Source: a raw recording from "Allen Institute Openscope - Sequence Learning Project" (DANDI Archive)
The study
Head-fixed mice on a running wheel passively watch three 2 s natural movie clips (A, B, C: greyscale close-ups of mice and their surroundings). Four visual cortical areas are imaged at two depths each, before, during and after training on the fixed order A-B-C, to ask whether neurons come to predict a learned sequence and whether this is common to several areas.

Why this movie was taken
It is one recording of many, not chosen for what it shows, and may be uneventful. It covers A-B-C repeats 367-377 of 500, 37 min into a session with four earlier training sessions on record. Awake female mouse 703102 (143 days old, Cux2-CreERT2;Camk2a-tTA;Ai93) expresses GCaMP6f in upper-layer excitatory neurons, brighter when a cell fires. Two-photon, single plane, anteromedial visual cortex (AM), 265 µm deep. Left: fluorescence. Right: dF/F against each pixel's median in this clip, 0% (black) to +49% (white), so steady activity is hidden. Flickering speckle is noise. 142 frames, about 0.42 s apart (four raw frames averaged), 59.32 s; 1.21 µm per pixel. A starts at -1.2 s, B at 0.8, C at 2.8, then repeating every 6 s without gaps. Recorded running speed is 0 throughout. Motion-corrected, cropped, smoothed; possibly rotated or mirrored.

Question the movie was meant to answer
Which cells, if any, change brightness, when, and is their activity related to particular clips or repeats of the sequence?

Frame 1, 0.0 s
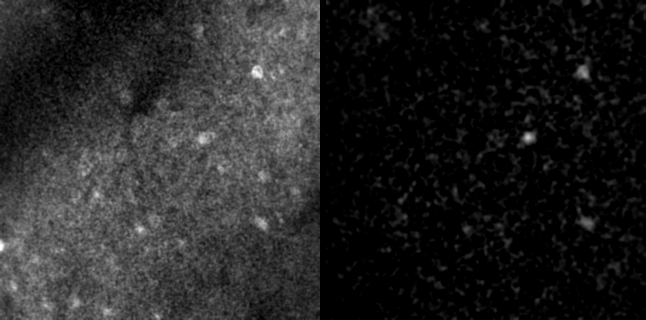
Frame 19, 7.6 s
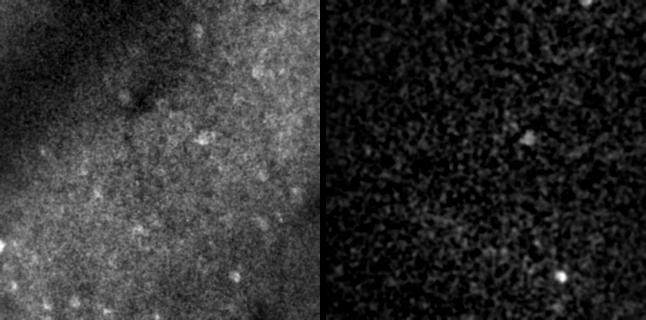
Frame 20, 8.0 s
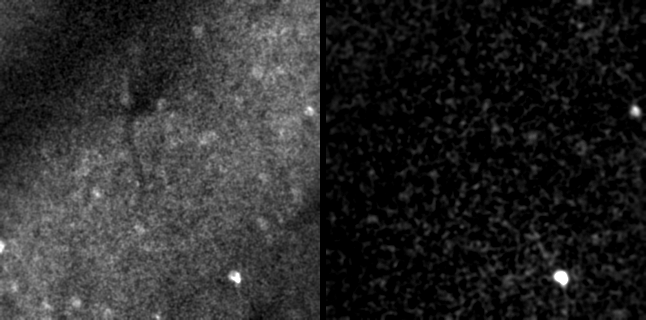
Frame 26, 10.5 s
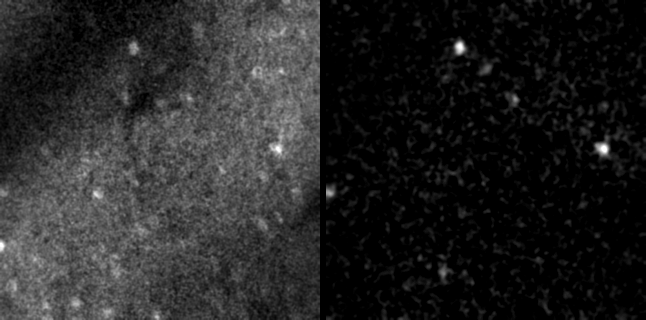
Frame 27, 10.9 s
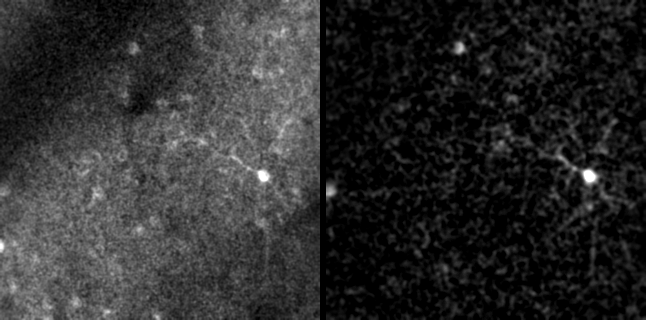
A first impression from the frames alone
One sparse AM neuron follows clip A across most repeats, without visible anticipation. Seen: the cell fires in eight of eleven A clips (0.0, 5.4, 17.3, 23.1, 29.4, 35.3, 41.2, 59.3 s). It is mostly first visible 0.3-0.7 s after onset, and it clearly fires only once elsewhere (7.6 s, in B). Comparison sessions in the notes, matched by position only, show the same preference with random order, so clip C is not needed before A. Inference: this is a stable sensory response with trial-to-trial failures. It is the clearest answer to the movie's question, and it argues against this cell being a learned-order predictor.

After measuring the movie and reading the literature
One visual-cortex cell reliably answers clip A
One nerve cell in a mouse's higher visual cortex lit up about 0.4 s into most showings of the same 2-second film clip (9 of 11 here), and a cell at the same place did so on two earlier days, once with the clips in random order, without brightening beforehand.

Three tests the claim would like could not be run: eye position, the full 500 repeats, and a session before training. One was run and failed: local structure does not confirm the cell's identity at 136 days (0.53 against a chance limit of 0.59).

Within those limits the cell does what the reader said. A compact soma brightens early in clip A: 9 of 11 A clips pass four times the noise, against 2 of 10 B and 0 of 10 C. The eight listed events are all present. The other three A clips carry small or absent responses (0.17, 0.12, 0.07 dF/F), so failures are partly low gain. Shuffling repeats gives p=0.0019 after correcting for 37 ROIs.

The response follows the clip. Half-rise is about 0.42 s after onset. Fluorescence just before A is no higher than earlier in C (-0.020±0.008), and even frames straddling onset are flat. Sampling is 0.42 s, so a lead shorter than that in spiking cannot be excluded.

A preceding C is not needed. At the registered place in two other sessions, a cell answers 9 of 9 A clips in random order (0 of 7 B, 0 of 8 C, 0 of 7 grey; 141 days) and 9 of 10 in fixed order (136 days). In random order it answered A after grey, A, B and C. Identity at 141 days is well supported (0.83 against 0.61). The random block followed 500 ordered repeats, so it does not show how an untrained animal would respond.

Three corrections. The cell is not singular: its neighbour passes in 7 of 11 A clips, and 16 of 37 ROIs carry clip-phase information. Selectivity need not be fixed: the neighbour's place fired in 5 of 11 B clips at 136 days. Amplitude differs between days (0.73, 0.93, 0.28), but running, focus and saturation differ too.

Contamination is unlikely but not closed. Trial amplitudes correlate weakly with the neighbour (0.11) and far cell (0.27), yet frame-wise correlations are 0.54 and 0.31, and regressing both out halves the A effect, as expected when a neighbour shares A timing. Averaging and smoothing blur onset but could not lock a soma to A; the one-minute excerpt could misstate reliability.

Seen: an A-locked, non-ramping response. Inferred: that it is sensory, and that it is one stable cell. The record reports no results, and no project paper was found. The nearest opened paper, PMC8397750, describes brief, time-precise movie episodes with unstable gain in V1. What is left is one AM example in one sequence-trained mouse, which does not test predictive coding generally.

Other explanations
1. Learned anticipation of A (about 3%): no pre-A rise and 9/9 A responses in random order. A content response reshaped by training is a different idea and remains open.
2. Eye movement, pupil or arousal locked to A (about 5%): running is 0 here and at P141 and different ROIs prefer A, B or C; eyes not testable.
3. Contamination by neighbour or far dendrite (about 3%): trial-amplitude correlation 0.11 and 0.27; compact soma map. Against my reading: frame-by-frame correlation with the neighbour is 0.54 and with the far cell 0.31, and regressing both out cuts the A effect from 0.180 to 0.085. The neighbour shares A timing, so this is over-correction, but some mixing is not excluded. At P136 the two differ clearly: the neighbour fires in 5/11 B, the cell in 0-1/11.
4. Chance or processing artefact (<1%): see the shuffle and repetition.
5. Amplitude loss through learning: mean A peak 0.73 (P136), 0.93 (P141), 0.28 (P143), but order, running (P136), focus and saturation differ. Not claimed.
Processing: four-frame averaging and smoothing blur onset and could spread light locally, and saturation clips large peaks at P136 (12 frames) and P141 (7) but not here (0). None could lock one soma to A. The one-minute excerpts (11 of 500 repeats) could misstate reliability.

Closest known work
Nearest: PMC8397750 (opened, passages): V1 neurons show short, time-precise episodes (about 0.6 s) to a repeated movie, timing stable and gain unstable across weeks. Same: brief, movie-locked, variable gain. Differs: V1, GCaMP6s, 30 repeats per session, no trained clip order, population scale.
PMC8397766 (opened, passages): V1 movie-response peaks appear and vanish over weeks; here a peak at one place persists for 7 days.
PMC10849505 (opened, passages): trained grating sequences in V1 L2/3; stimulus-selective cells and omission effects; single cells not tracked across days.
PMC10619982 (abstract only): movie-fields in most visual neurons.
Left as new: one AM example, in a sequence-trained mouse, seen in and out of the trained order.

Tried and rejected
Uniqueness: rejected (neighbour 7/11 A; 16 of 37 ROIs clip-modulated). Anticipation: rejected at 0.42 s resolution. Three above-threshold C clips at P136 in a check came from a counting window that ran 0.15 s into A; recounted 0/10. The B event at P141 (0.43) was the same fault; recounted 0/7. The raised pre-A level at P141 is decay from A-after-A; absent with a non-A predecessor. Learning-related amplitude drop: not separable from focus, state and saturation. Footprint match of the neighbour: fails in both sessions (0.47, 0.31). Stability of the neighbour's selectivity: it fired in 5/11 B at P136 and 2/7 grey after A at P141. Far cell: not A-locked here (p=0.09), but weakly A-phased at P136 (VE 0.24, p=0.0025).

